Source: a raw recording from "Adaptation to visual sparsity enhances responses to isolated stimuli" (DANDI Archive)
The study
The authors image genetically targeted neurons of the ON (brightening) and OFF (darkening) motion pathways in living, head-fixed flies viewing light and dark patterns, and ask how these neurons adapt to stimulus sparsity, that is, whether contrast changes are rare and isolated or dense.

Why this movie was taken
It is one of many recordings across cell types (including Tm1, Mi1, Tm3, T4/T5), not chosen for what it shows, and may be uneventful. Tm1 neurons, OFF-pathway medulla cells, express GCaMP6f (brighter = more calcium; w+; R41G07AD/UAS-GC6f; R74G01DBD/+) in a 2-7-day-old female; optic lobe, one two-photon plane, 930 nm. Top: fluorescence, gamma 0.8. Bottom: difference from each pixel's median in the clip (grey none, white brighter, black dimmer). First minute (0-59.69 s) of 15 min; 195 frames, each averaging 4 raw frames at a stated 13 frames/s (the file also carries a conflicting rate of 3), about 0.31 s apart. Background subtracted, smoothed, enlarged 2x; alignment jumps undone in 34 raw frames. Remaining whole-image jumps are not neural activity; paired black and white edges may be tissue motion, speckle is photon noise, faint stripes stray stimulus light. Stimulus identity and timing, scale and orientation are not recorded.

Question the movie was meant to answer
Does Tm1 calcium fluorescence change during the visual stimulation experiment, and if so where, when and in what direction?

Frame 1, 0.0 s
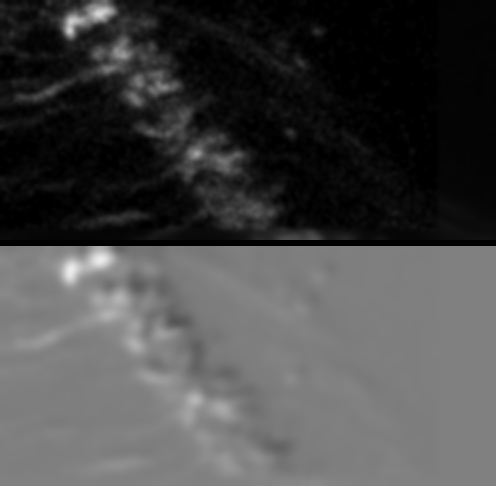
Tm1 neurons carry light-decrement signals from the medulla to the lobula, roughly one cell per visual column. In other work, darkening in a column's small patch of visual space reaches Tm1 mainly through the lamina neuron L2, depolarizing it. Calcium then enters its arbors and drives transmitter release onto partners that include the direction-selective T5 cells. GCaMP6f brightens as that calcium rises, so OFF events should produce brief, column-restricted brightening, and brightening light little change or a dip. The experiment probes how such responses depend on whether contrast changes are rare or dense.

Here the Tm1 arbors form an oblique band of repeating clumps, probably neighbouring columns within one neuropil layer. Thin neurites run off one side, probably axons; whether the band is a medulla layer or the lobula terminals cannot be settled from this plane. The arbors show measurable resting fluorescence, uneven from clump to clump, with the pair at one end of the band brightest and well above its clip median. That could be raised calcium, but most of the band is lighter on the neurite side and darker on the opposite side, the signature of tissue sitting displaced from its usual position. Activity therefore cannot yet be inferred.

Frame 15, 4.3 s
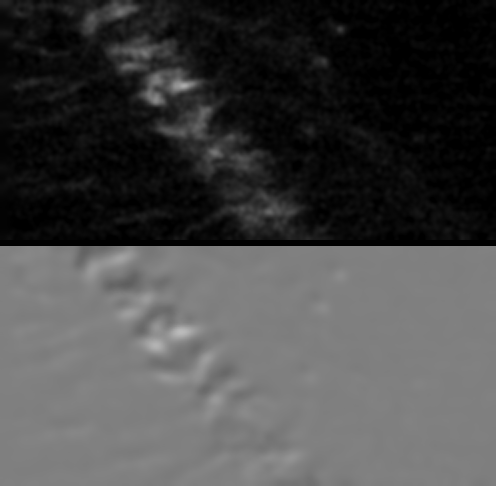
One Tm1 column may have just taken up calcium. The third clump along the band brightens at 4.3 s in both its parts, while the adjoining arbors stay similar or dim. A shift of the whole tissue should affect neighbours together, so this local rise looks like one column's OFF response, probably through depolarization and voltage-gated calcium entry. It rests on a single time point, though, and the band has moved again, so a tilt bringing that arbor into the plane remains possible.

The brightest pair at the band's end loses more than half of its excess by 0.6 s and the rest by 1.2 s, then stays dim. It remains dimmer when the band returns close to its starting position, so sideways displacement does not explain the loss. Decaying calcium fits, but so does a focus change, since the nearby neurite dims too. The general dimming and blurring near 2.8 s spans all columns and partly reverses, so it is more likely movement than Tm1 inhibition.

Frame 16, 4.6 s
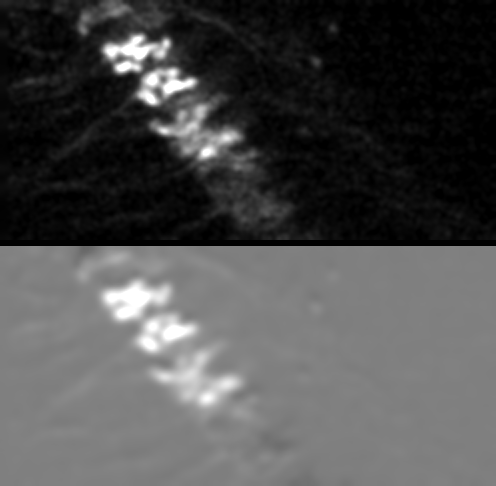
Several neighbouring Tm1 columns have now taken up calcium together. Within one 0.31 s step the second and third clumps rise to saturation and the fourth and fifth brighten moderately, while the clump at the near end rises only slightly and those at the far end stay at rest. The active arbors have no matching dark edge, so the small shift of the band cannot explain them, and a focus change would hardly spare both ends. This makes the third clump's faint rise at 4.3 s more likely the start of this response than a tilt.

The fifth clump is only partly active: its compact spot and adjoining branch brighten, while the part away from the neurites stays near rest, so this clump may hold processes of more than one cell. Thin neurites leading from the third and fifth clumps also become visible, so calcium probably rises in the attached processes too.

The likely cause is darkening over a few adjacent points in visual space, depolarizing these cells and opening voltage-gated calcium channels. Stimulus timing is unrecorded, so the OFF trigger remains an inference. Slight dimming at the far end is too small to call inhibition.

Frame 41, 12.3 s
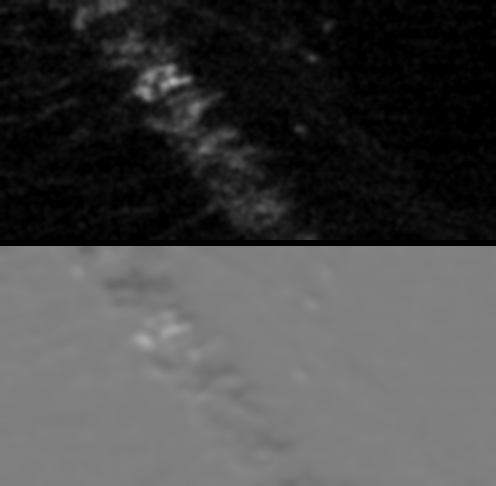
The Tm1 columns clear the 4.6 s response quickly, then take up calcium together a second time, more weakly and in sequence. By 5.8 s the second, fourth and fifth clumps are back near rest. At 7.4 s the first to fourth columns rise together, the third about doubling, while the far end is still at rest. At 7.7 s the fifth column, the far end and the arbor beyond it join as the first three begin to fade, and most have cleared by 8.0-8.3 s. The band is displaced around this time, but an order running from the near end to the far end is not what a whole-tissue shift would produce. Darkening that crossed neighbouring points in visual space is a likely cause.

In other work Tm1 responds transiently to darkening. Here, repolarization probably closed the calcium channels while pumps and exchangers removed calcium, and GCaMP6f unbinding would add some lag.

The third column behaves differently, rising again on its own at 5.8-6.2 s and staying mildly raised from 8.6 to 12.3 s, so it probably receives repeated or continuing weak input. The second clump ends below its median, but that median may include activity, so this is not evidence of inhibition.

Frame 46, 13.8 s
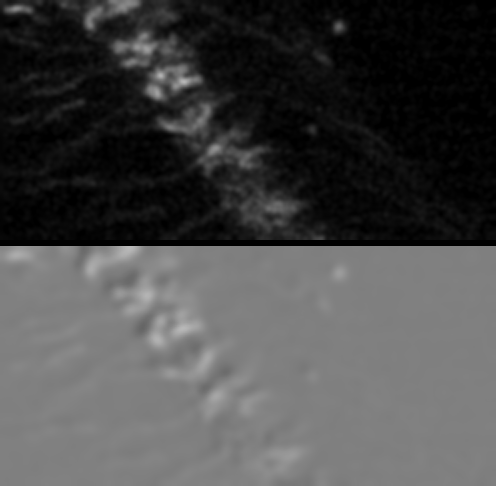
The Tm1 columns take up calcium in a third shared response, now strongly along almost the whole imaged band and again in sequence. Only the third column stays mildly raised through 12.9 s. At 13.2 s the fifth clump and the far end, quiet at 4.6 s, brighten strongly and the fourth more weakly, while the second is still below its median. By 13.5 s the first and second have joined and the third peaks, as the far end already fades. This staggered order, with little displacement, argues against movement or a focus change.

The order is the reverse of that at 7.4-7.7 s, when the near end led, so no fixed delay between columns explains it. Neighbouring columns view neighbouring points, so darkening may have swept across the eye in the opposite direction, or struck patches at slightly different times. Neurites brighten too, so calcium probably rises along the processes leaving the arbors.

By 13.8 s most arbors are dimming, consistent with another brief transient as calcium is cleared. The band has also shifted, so its paired light and dark edges obscure how far each column has recovered.

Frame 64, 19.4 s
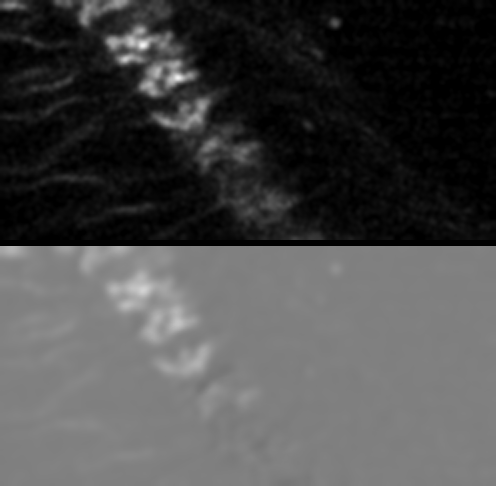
Tm1 columns can respond singly as well as in groups. By 14.8 s the third shared response has cleared, then at 15.4-15.7 s the third column alone takes up calcium strongly while its neighbours stay at rest. Neither movement nor focus should select one arbor, so this is good evidence for column-restricted input, probably darkening confined to that cell's small receptive field. A faint neurite on that column's axon side brightens with it.

The third column is almost back to its median by 16.6 s, then rises modestly at 17.5 and 18.5 s. Its rapid clearance makes slow calcium removal a poorer explanation for its earlier lingering excess than repeated or continuing weak input, although spontaneous activity is possible.

At 19.4 s the first to fourth columns brighten together, the fifth weakly, and the far end stays near rest. Several neurites brighten too, suggesting calcium is rising in processes as well as arbors. The band has hardly shifted since 18.5 s, favouring a fourth shared response, starting from the near end.

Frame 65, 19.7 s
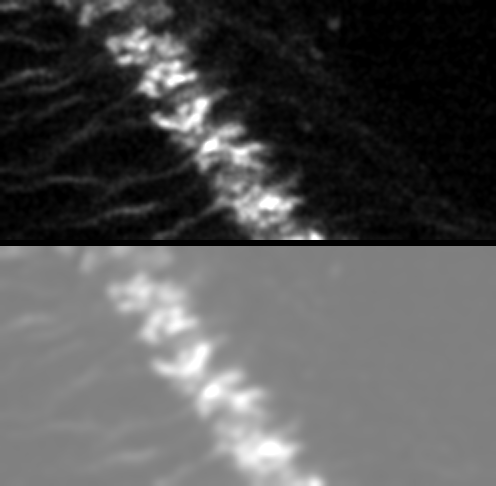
The fourth shared Tm1 response now spreads to the far end of the band, so nearly every imaged column has taken up calcium. Within one step the fifth clump and the far end go from weak or resting signal to near saturation. The third and fourth columns brighten further, the second rises too, unequally in its two parts, and the first holds or rises slightly. The arbors hold their positions, so displacement does not explain this.

The order matches that at 7.4-7.7 s and is roughly the reverse of that at 13.2-13.5 s, when the far end led and the first two columns followed. A fixed difference in column speed or indicator kinetics would not reverse, so the sequence more likely follows the input: perhaps a dark border moving one way and then the other, or patches darkening at different times. Three passes, alternating in order and about 6 s apart, favour the moving border without proving it.

Neurites joining the fifth and far-end arbors brighten with them, again suggesting that calcium rises in the attached processes, by local entry, spread, or both.

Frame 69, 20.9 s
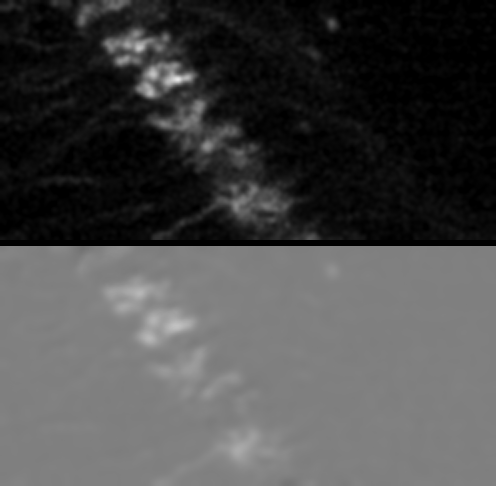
The Tm1 columns are ending their fourth shared response, each at its own time. The fifth column, which joined late, loses about half of its signal by 20.0 s, and the far end most of its signal by 20.3 s. The third and fourth stay near display saturation through 20.3 s; the fourth then drops sharply by 20.6 s, while the third declines mainly by 20.9 s. A focus change would hardly produce this column-by-column order. Input probably lasted longer, or was renewed, in the third and fourth columns, although a higher calcium peak hidden by saturation would also delay their decline.

The second column dims by 20.3 s and brightens again at 20.6 s. This rebound remains when the small shift of the band is allowed for, so another brief OFF input to that column is likely.

By 20.9 s the second and third remain moderately raised, and the far end weakly. Most neurites have faded, consistent with calcium clearance after channel closure, but one joining the far-end arbor remains visible, through residual calcium or better focus.

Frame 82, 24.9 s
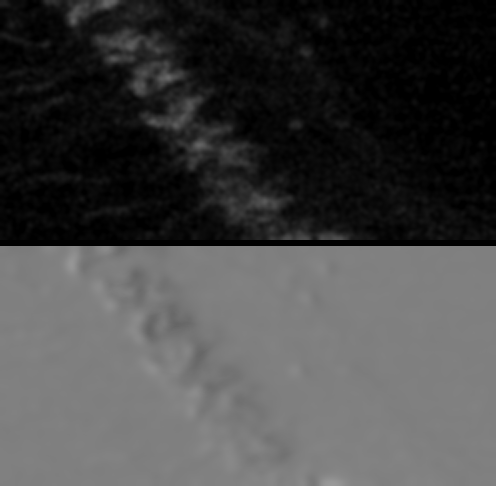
The Tm1 columns finish clearing calcium from the fourth shared response, and then the third column alone is weakly active again. The third column loses most of its excess by 21.5 s, while the second and the far end decline more slowly and approach rest by 22.2-22.8 s. The neurite joining the far-end arbor fades with it.

At 23.7 s the third column is mildly raised, the fourth slightly so, and the second a little below its median. By 24.3 s only the third remains raised, in both its parts. The band barely moves between these times, so a small column-restricted calcium rise is likely, perhaps from weak darkening in that receptive field or spontaneous input. It is far weaker than at 15.7 s. A separate neurite beside the band brightens for a moment at 24.0 s without a matching arbor, so some labelled cells probably have their arbors outside this plane.

By 24.9 s the third column's excess has gone, although the band has shifted and its paired edges hide any small remainder.

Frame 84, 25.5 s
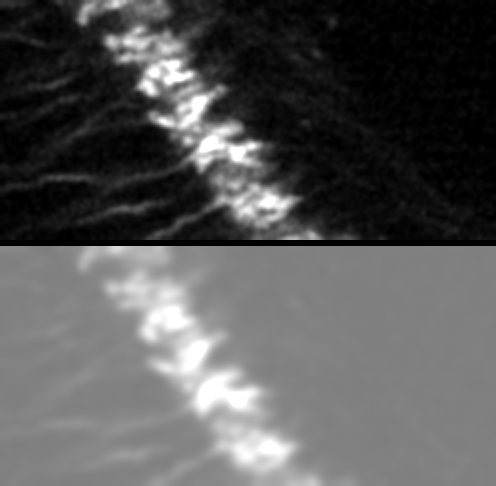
The Tm1 columns take up calcium in a fifth shared response, which runs along the band from the far end. At 24.9 s all the arbors within the band are near rest. At 25.2 s the far end saturates and the fifth column brightens strongly, the fourth only slightly, while columns nearer the other end remain at or near their medians. By 25.5 s these have joined, the first and second less strongly, and the far end is already fading. The band shifts, but whole arbors brighten far beyond any edge effect.

This repeats the order at 13.2-13.5 s and opposes that at 7.4-7.7 and 19.4-19.7 s. An input that alternates direction across the eye, perhaps a moving dark border, now looks more plausible, though patches darkening separately could still mimic it.

Neurites of the fifth and far-end columns brighten at 25.2 s and others at 25.5 s. They thus follow their arbors' timing, favouring calcium entry or spread within each cell over a focus change.

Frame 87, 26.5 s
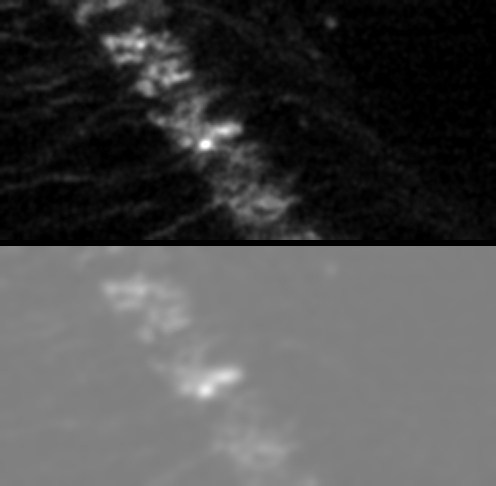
The Tm1 columns are clearing calcium from their fifth shared response, but unevenly. Most arbors lose much of their signal between 25.5 and 25.8 s, and their neurites fade over the same interval, as expected when input ends and pumps and exchangers outpace calcium entry. The fourth column and the far end keep declining to weakly raised levels by 26.5 s.

The fifth clump splits functionally: the part away from the neurite side falls quickly, while a compact spot and the branch beside it stay bright. The same spot and branch were active at 4.6 s while the opposite part stayed near rest. This clump may therefore contain processes of two cells with different input, or one arbor with locally prolonged calcium. A small focus change would hardly favour this patch alone.

The second column rebounds at 26.2 s while the third holds and the far end dims, then all fall. The rebound remains when the slight shift of the band is allowed for, so brief renewed darkening there is likely. Clearance does not retrace the onset order, suggesting that input duration or peak calcium differed between columns.

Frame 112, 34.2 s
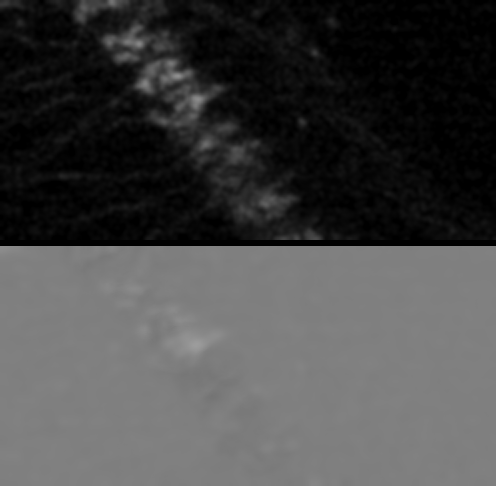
The Tm1 columns finish clearing the fifth shared response, fall quiet, and then take up calcium together in a sixth, which runs from the near end to the far end. By 27.7 s the fifth clump's bright spot has largely faded, while the third column is strongly raised, probably by renewed input. All columns are near rest by 28.9 s. At 31.7 s the first to fourth columns and several neurites brighten, the fifth weakly, while the far end is still at rest. At 32.0 s the fourth and fifth rise further and the far end joins, and the arbor beyond it peaks last, at 32.3 s. This is again opposite to the preceding pass, at 25.2-25.5 s, and follows it by about 6 s, so an input alternating direction across the eye becomes more likely.

Most columns have cleared by 32.6 s, the arbor beyond the far end more slowly. The third and fourth then rise again at 32.9-33.2 s, probably through local input.

At 34.2 s the fourth clump's brightness has moved from its neurite-side arm to a patch and branch opposite. Two cells' processes may overlap here, although a focus change could also do this.

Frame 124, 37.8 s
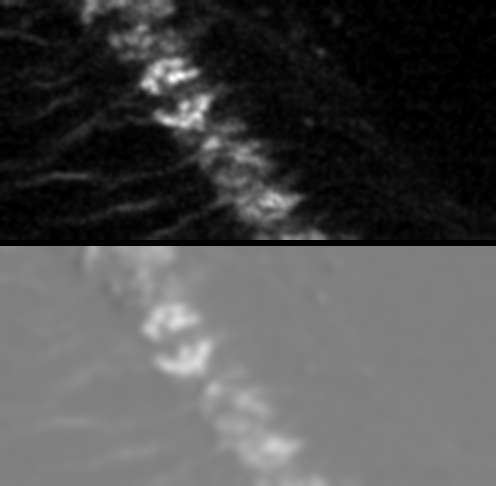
The Tm1 columns fall quiet, then take up calcium together in a seventh shared response, which runs from the far end. The fourth clump's excess has gone by 34.8 s, so it was brief. Most arbors then stay near their medians through 37.2 s; small rises in the first at 35.4 s and the second at 36.0-36.3 s are the exceptions. At 37.5 s the far end and the arbor beyond it are already clearly raised and the fifth column less so, while the first is still at rest. By 37.8 s the third and fourth columns are brightest, the first has joined, the second rises only weakly, and the arbor beyond the far end is already fading. Several neurites brighten too.

This order opposes the pass at 31.7-32.3 s and comes about 6 s after it, as an input alternating direction across the eye predicts. The weak second column shows that the same pass drives neighbouring columns unequally.

The fourth clump now brightens mainly in its body and neurite-side arm, while the branch opposite gets no brighter than at 34.2 s. This modestly supports two cells' processes overlapping there, though focus could still contribute.

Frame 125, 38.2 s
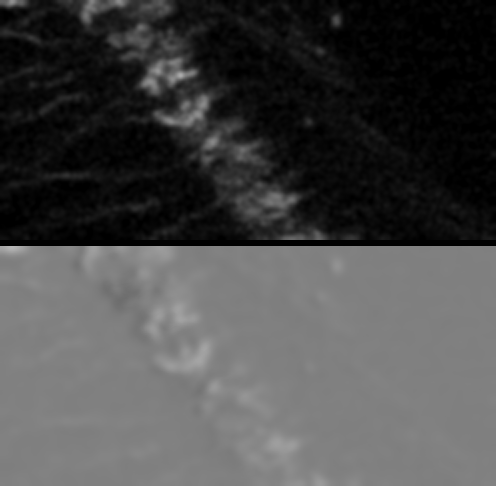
The Tm1 columns are already clearing calcium from the seventh shared response. Within 0.31 s the third, fourth and far-end columns lose about two thirds of their excess, the fifth and second also decline, and the first falls less steeply. All now sit at weakly to moderately raised levels, although the far end had risen first, so input probably outlasted the front of the response there. It differs from the response at 19.4-19.7 s, in which the third and fourth columns stayed high after others had fallen. Their OFF input probably ended sooner this time, letting pumps and exchangers outpace calcium entry.

Neurites near the fifth and far-end columns fade with the arbors, as falling calcium would predict. The fourth clump's body and neurite-side arm dim together, consistent with both belonging to one cell.

Focus may contribute to the dimming: a patch at the field edge on the neurite side and a small spot and faint fibres across the band become clearer, so these are not secure calcium rises.

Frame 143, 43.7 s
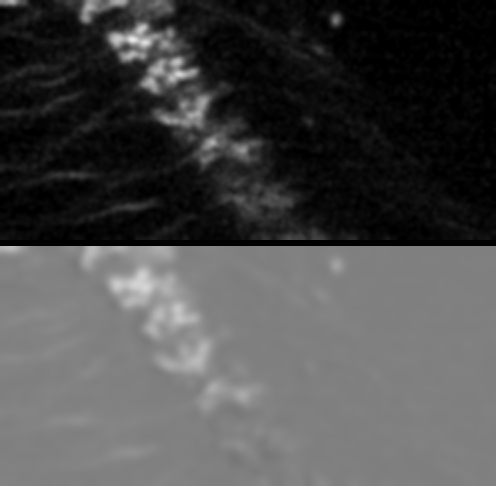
After the seventh response, the Tm1 columns switch to local activity, then take up calcium together in an eighth shared response. Most are near or below their medians by 39.1 s, completing that clearance. At 40.0 s only the second and third are clearly raised; by 40.9 s the second is stronger while the third is below its median, and by 41.8 s the second has mostly cleared. Adjacent cells thus follow separate inputs, probably darkening at different points in visual space.

By 43.7 s calcium is high in the first to third columns, grading down through the fourth and fifth to a far end near rest. This resembles 19.4 and 31.7 s, so input may again be advancing from the near end, although a stationary graded stimulus would look the same at this moment. Several neurites brighten too.

The isolated spot beside the band is equally clear at 39.1 s, when the columns are quiet. It therefore probably tracks focus, and focus alone does not explain this response.

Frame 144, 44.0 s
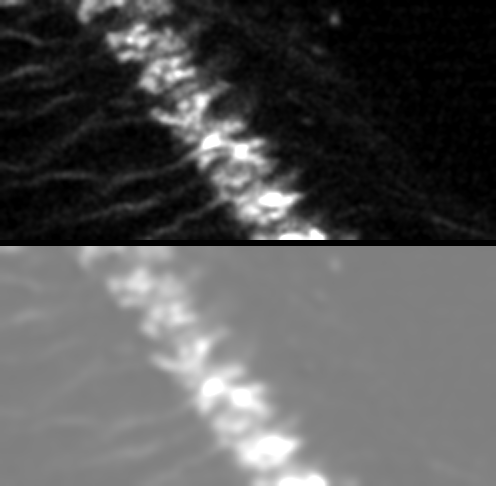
The eighth shared Tm1 response has spread from the near end to the far end of the band. Within 0.31 s the fifth column and the far end rise from weak or resting calcium to saturation, as does an arbor beyond the far end. The fourth more than doubles its excess, while the first to third, already high, rise much less. This weakens the stationary graded stimulus considered at 43.7 s, since the far columns overtake the near ones that led.

The neurites joining the fifth and far-end arbors brighten with them, consistent with calcium rising throughout those cells. The isolated spot dims meanwhile, so a general gain in focus is unlikely.

The order matches 7.4-7.7, 19.4-19.7 and 31.7-32.3 s and opposes 13.2-13.5, 25.2-25.5 and 37.5-37.8 s. These seven passes are 5.8-6.5 s apart and alternate in order every time. A repeating dark border that alternates direction is therefore probable. Spontaneous timing now looks unlikely, though without a stimulus record separately darkened patches remain possible.

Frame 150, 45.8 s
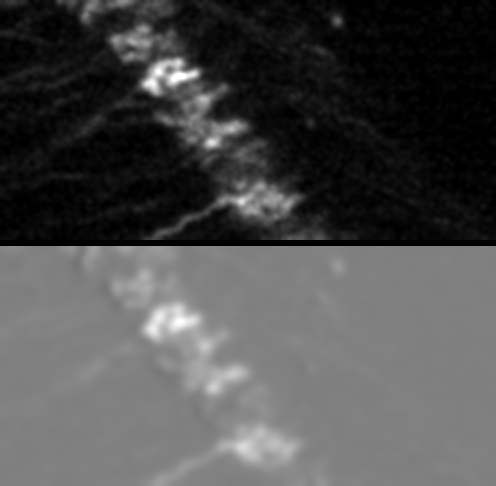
The Tm1 columns leave the eighth shared response through separate local calcium rises rather than a uniform decay. Most columns dim by 44.3 s, but the second keeps rising, saturating at 44.6 s. The far-end column partly clears, then rebounds by 45.2 s. The third brightens abruptly at 45.5 s along with a neurite on its axon side. This order does not follow the band, so a second sweep is unlikely; darkening at scattered points in visual space is more plausible.

The far-end neurite brightens from 44.6 s and is brighter than at 44.0 s, although its arbor is dimmer. The isolated spot brightens too, so focus may contribute, but other neurites fade while this one persists, favouring raised calcium, perhaps in a different cell sharing that clump.

The fifth clump's compact spot and adjoining branch brighten again at 44.9 s and stay high, as at 26.5 s, while the opposite part fades. At 44.9 s the branch of the fourth clump away from the neurites also rises strongly while the neurite-side arm declines. These repeats strengthen the idea that two cells overlap in each clump, although local calcium domains within one arbor could recur too.

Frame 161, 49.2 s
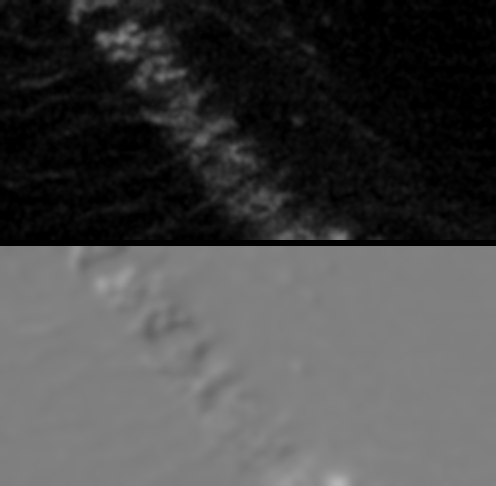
The Tm1 columns clear the calcium left after the eighth response, then show brief rises one at a time. By 46.5 s the third, fifth and far-end columns have lost most of their excess, which fits calcium entry ending and extrusion taking over.

A clump between the fifth and far-end columns, previously inconspicuous, is modestly raised at 47.1-47.7 s as the far end rests. At 48.0 s the second column takes up calcium strongly, the third only slightly, and most of this has cleared by 48.6 s. Such scattered order suggests separate local darkening rather than a sweep, though spontaneous input is possible. By 49.2 s an arbor beyond the far end brightens while most columns are near or below their medians. A pass from the far end is due about now if the 6 s alternation continues, so this may be its leading edge. Displacement probably contributes to the dark patches, so they do not establish inhibition.

The neurite that meets the far-end arbor nearly vanishes at 47.1 s, then reappears at 47.4-48.0 s while the far end stays near rest but the clump beside it is raised. It may belong to a cell of that clump, though focus could contribute.

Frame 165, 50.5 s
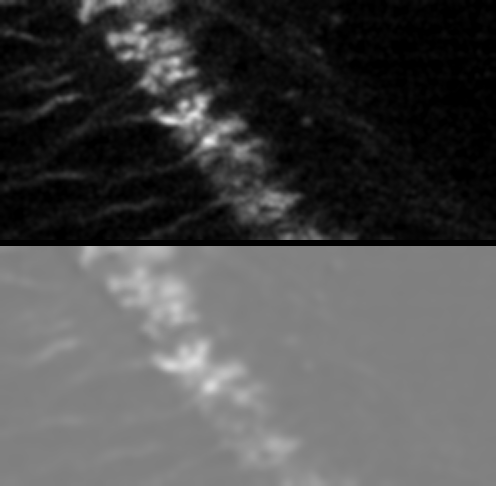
The Tm1 columns take up calcium in a ninth shared response, which travels from the far end to the near end. At 49.5 s the far end and the arbor beyond it saturate, the fifth column and its neighbouring clump brighten strongly and the fourth moderately, while the first to third are still near their medians. By 49.8 s the first to fourth have joined and the far end is declining. The arbor beyond the far end was already raised at 49.2 s, so that rise was probably the leading edge of this response.

This response comes about 6 s after the one at 43.7-44.0 s and runs in the opposite order, as a dark border alternating direction predicts. Independently timed patches or spontaneous activity now look less likely.

All columns decline from 49.8 to 50.5 s, as expected when calcium entry ends and extrusion dominates. The fourth and the fifth's compact spot remain brightest, and several neurites are still visible, so clearance is incomplete.

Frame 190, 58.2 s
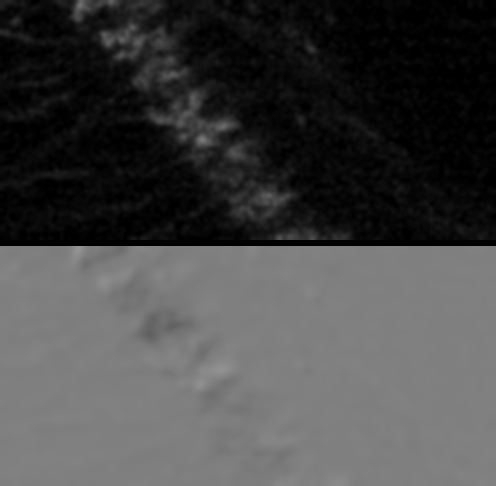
The Tm1 columns leave the ninth shared response through separate local calcium rises, then take up calcium together a tenth time. At 51.7 s the far-end column rebounds while most others stay low, so it probably received renewed input. By 52.6-52.9 s the third and then the second column are strongly raised, with a neurite on the third's axon side; at 54.2 s mainly the second remains, and at 54.5 s the fourth rises. This order follows no sweep, favouring darkening at scattered points in visual space.

All columns are near or below their medians at 55.7 s. At 56.0 s the first column rises strongly, the fourth about doubles, and several neurites brighten, while the fifth and the far end are still at rest. At 56.3 s the fifth, the far end and the arbor beyond it join as the first declines. This is again a near-to-far response, weaker than at 44.0 s, in the direction and at the time the 6 s alternation predicts.

The second column is strongly raised on its own at 56.9-57.2 s, and the fifth's spot and branch at 57.5-57.8 s. By 58.2 s most of these have cleared. The third remains dimmest relative to its median, which its frequent activity probably inflates, so inhibition is not established.

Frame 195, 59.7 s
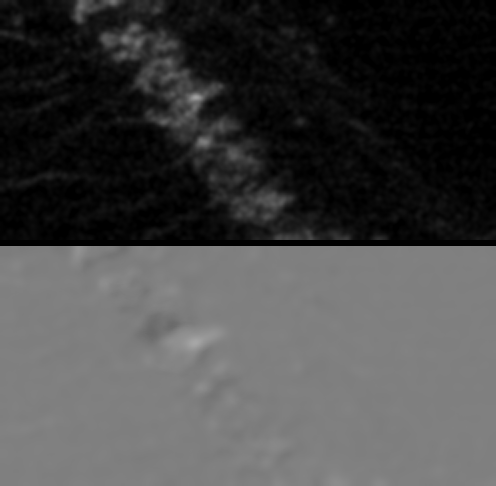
The Tm1 columns end the clip with small, local calcium rises rather than a shared response. The second column brightens alone at 59.1 s and has lost most of that excess by 59.4 s, as expected from a brief input followed by calcium extrusion. Its neighbours barely change, so darkening confined to one receptive field is more likely than movement, though spontaneous input is possible.

At 59.7 s a patch of the fourth clump and its branch away from the neurites brighten, while the neurite-side arm does not. The same branch was active at 34.2 and 44.9 s without the arm and did not share the arm's strong rise at 37.8 s, which strengthens the idea that two cells' processes overlap here. The rise at 59.7 s itself rests on one time point.

The third column stays at or below its activity-inflated median, so inhibition remains unproven. Over this minute, Tm1 calcium clearly changes, mainly as transient increases, sometimes in single columns and about every 6 s sweeping along the band in alternating directions. Linking these to OFF stimuli still needs the stimulus record.

